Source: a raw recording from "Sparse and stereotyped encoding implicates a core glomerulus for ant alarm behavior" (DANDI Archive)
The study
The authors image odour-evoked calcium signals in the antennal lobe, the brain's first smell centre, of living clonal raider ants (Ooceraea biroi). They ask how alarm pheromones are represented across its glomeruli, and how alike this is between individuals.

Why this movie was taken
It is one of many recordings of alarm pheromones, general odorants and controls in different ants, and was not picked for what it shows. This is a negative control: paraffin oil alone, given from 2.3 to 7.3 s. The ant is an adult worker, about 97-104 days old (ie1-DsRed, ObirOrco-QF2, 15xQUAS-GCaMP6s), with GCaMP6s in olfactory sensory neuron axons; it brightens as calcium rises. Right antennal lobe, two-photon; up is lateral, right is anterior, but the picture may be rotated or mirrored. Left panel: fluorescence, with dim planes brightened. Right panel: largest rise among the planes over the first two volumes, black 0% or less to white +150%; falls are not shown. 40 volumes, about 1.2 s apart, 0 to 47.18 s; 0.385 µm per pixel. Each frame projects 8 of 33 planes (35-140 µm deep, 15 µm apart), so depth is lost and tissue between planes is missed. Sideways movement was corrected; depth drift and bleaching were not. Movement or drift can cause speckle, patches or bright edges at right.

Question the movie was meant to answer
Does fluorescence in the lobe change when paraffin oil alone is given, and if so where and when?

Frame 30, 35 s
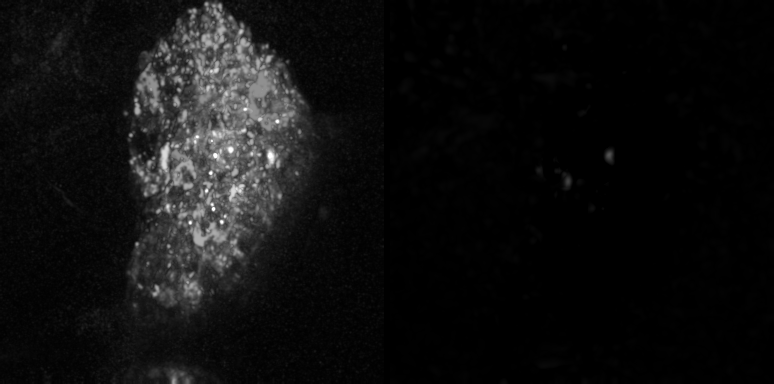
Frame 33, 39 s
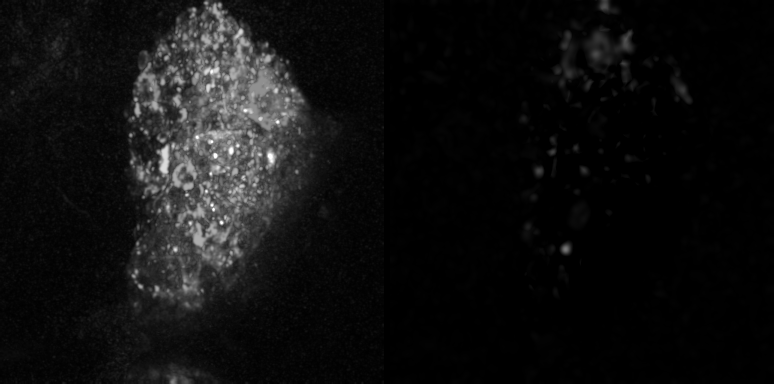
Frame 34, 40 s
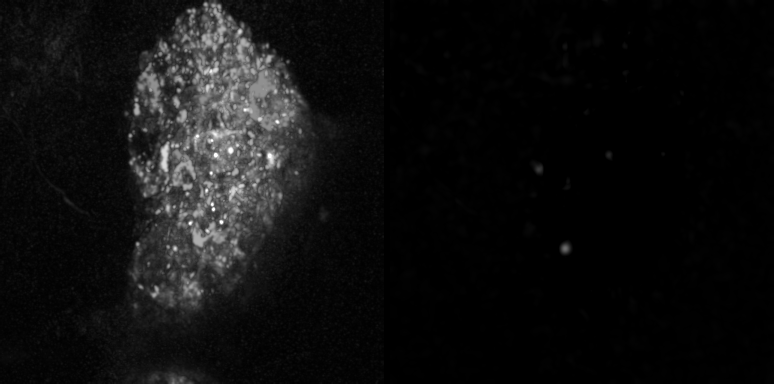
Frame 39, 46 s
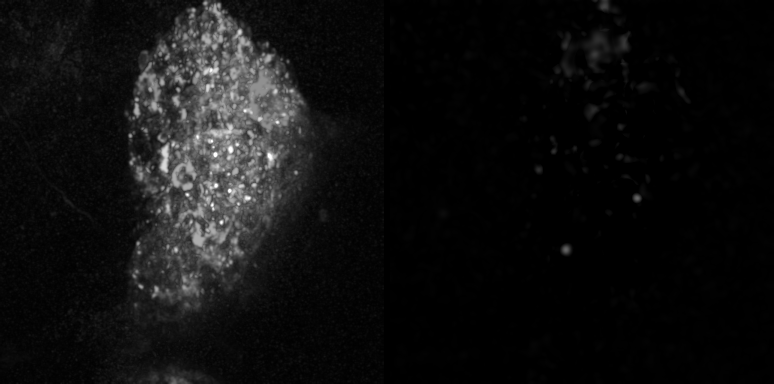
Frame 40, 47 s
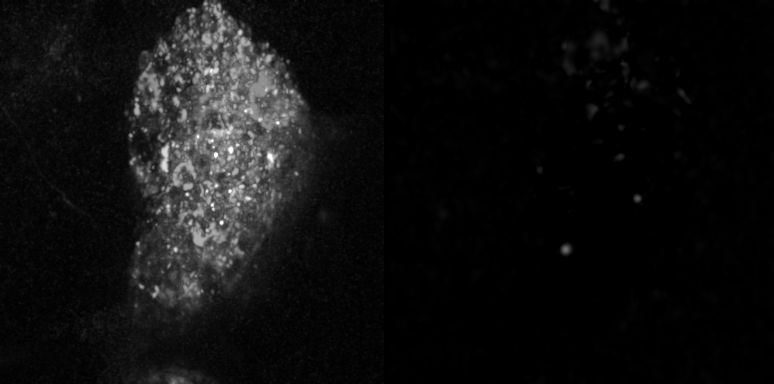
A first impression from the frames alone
One medial punctum switches on within one volume and stays on to the end. Seen: the punctum is absent at 38 s and present at 39 s, although the surrounding anatomy is almost the same in both volumes. It then holds its place, with a steady rise of about 50-70%, through the return at 40 s and the shift at 46 s. Neighbouring rises come and go with depth; this one does not. GCaMP6s signals from a short burst should fade within a few volumes. Inference: this is either sustained calcium in one varicosity (local injury, a failing terminal, or calcium release from internal stores) or a bright vesicle or aggregate that arrived and stopped. Both would be events inside an axon, unrelated to odour.

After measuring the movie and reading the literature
One ant nerve-ending spot lights up and stays
In one ant given only paraffin oil, one of about 240 bright spots in the smell centre switched on abruptly about 31 seconds after the oil ended and stayed on for the remaining 8 seconds; raised calcium in a single nerve ending is the likeliest cause, but laser damage or a moving particle is not excluded.

The decisive tests for calcium are missing. There is no raw plane, calcium-insensitive channel or following trial, and only one paraffin recording, so the cause of this event is not established. The event itself is clear.

In a paraffin control, one punctum in the dim medial neuropil switched on at frame 33 (39 s), about 31 s after the oil ended, and stayed to the end. It is 1 of 240 puncta at that time and the only such switch in 4,646 overlapping tests in this movie, with no switch-off. Grey level went from 52-105 to 168-204. Background-subtracted contrast rose 8.1-fold while 33 neighbours changed 0.71-1.28-fold; it then neither decayed nor widened over eight volumes. The displayed +51 to +67% is damped.

Could the projection have made it? Eight planes are merged and separately aligned, so a change confined to one sparse plane is possible. The onset coincides with a lobe shift, and later brightness correlates weakly with apex shift (rho 0.48, p 0.23). Against this, the spot stayed when the apex returned, and earlier frames with matching surroundings, or with larger shifts, lack it. A second onset at frame 39 spans two frames, and depth is not excluded there.

Similar late switches occur in four of five other movies, six in all, but only in odour trials, with none in the same ant's other trial. Two switch-offs were also found, so depth flicker may supply some. The strongest parallel, found separately, is in 15998205: four neighbouring puncta rise together at frame 38. Surrounding tissue with the cluster masked matched the later state before they lit, so depth does not explain it. Branches of one axon would behave so. Linking the solitary control spot to that cluster is inference.

A sustained calcium rise in one sensory ending is favoured at about 45%. Laser damage (20%) can make persistent spots, though reported ones grew gradually at higher power. A particle that arrived and stopped (22%) also fits the abrupt, flat course. One dim blob 11.5 um away vanished between frames 32 and 33, but would have to move about 10 um/s; no bright one was seen, and an inserted synthetic particle was recovered.

The source paper could not be read. Its sister paper measures frames 9-14 and would overlook this. The nearest result opened is spontaneous activity in pupal ant sensory neurons (abstract). What remains as new is narrow: one adult punctum, real and persistent, of unsettled cause.

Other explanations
1. Two-photon photodamage spot or laser injury, about 20%. For: abrupt, no decay, trial label t122, a possible second onset at f39. Against: PMC4208781 spots grow gradually under high power; here brightness and width are flat. Injury may itself raise calcium.
2. Vesicle, aggregate, cell or debris that arrived and stopped, about 22%. For: round, stable, unseen tissue between planes. A dim spot (32 grey) at (221,165) in f32 is gone by f33-36; it could be a precursor, though it is 30 px (11.5 um) away, about a third as bright, and would need about 10 um/s, fast for axonal transport. Against: no single-volume bright blob within 40 px in f21-39; a synthetic particle placed in f32 was recovered by the same search.
3. Depth change or independent per-plane alignment in a sparse plane, about 12%. For: onset coincides with a lobe shift; rho 0.48 with apex afterwards (p 0.23); 8 planes merged and the holding plane unknown. Against: it stays when the apex returns; matching earlier frames lack it.
4. Paraffin response, about 1%: one spot, 31 s after offset.

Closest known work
Nearest opened: PMC13733831 (abstract only): spontaneous calcium transients in O. biroi OSNs with GCaMP6s. Same species, cells and indicator; it concerns pupae and development. Left as new: a single persistent punctum in an adult lobe.
PMC8270923 (opened, passages): unstimulated Xenopus OSN terminals scarcely show distinct events; discusses axon-specific against local calcium. 
PMC4208781 (opened, passages): scanning-induced fluorescent spots in brain tissue; gradual, higher power, label-free.
PMC11265976 (opened): same preparation, none found.
PMC3226658 (not opened): calcium stores in Drosophila ORN terminals during adaptation.
PMC8973397 (not opened): axonal calcium rise before fragmentation after axotomy.

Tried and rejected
Splice or repeated frames: none. Same spot in the same ant's other trial: registration too poor (r 0.53 to 0.22), no conclusion. Approaching particle: one dim candidate only, synthetic control recovered. 
Withdrawn from my first draft: the numerical statement about the share of depth not imaged, which I had not measured, and the breadth of 'recurrent': the census gives 7 ONs and 2 OFFs, an excess that is not significant (two-sided binomial p = 0.18, by hand), and all but the main one are in odour trials. Some ONs have weak local correlation (16005234 f27 0.78-0.83). 
Set aside as depth or movement: 16000548 (125,231), whose loss at f38 coincides with correlation 0.57; 16005234 (81,289), which flickers; main (128,230), on a bright edge. Onsets at f5-16 in odour trials cannot be separated from odour responses.

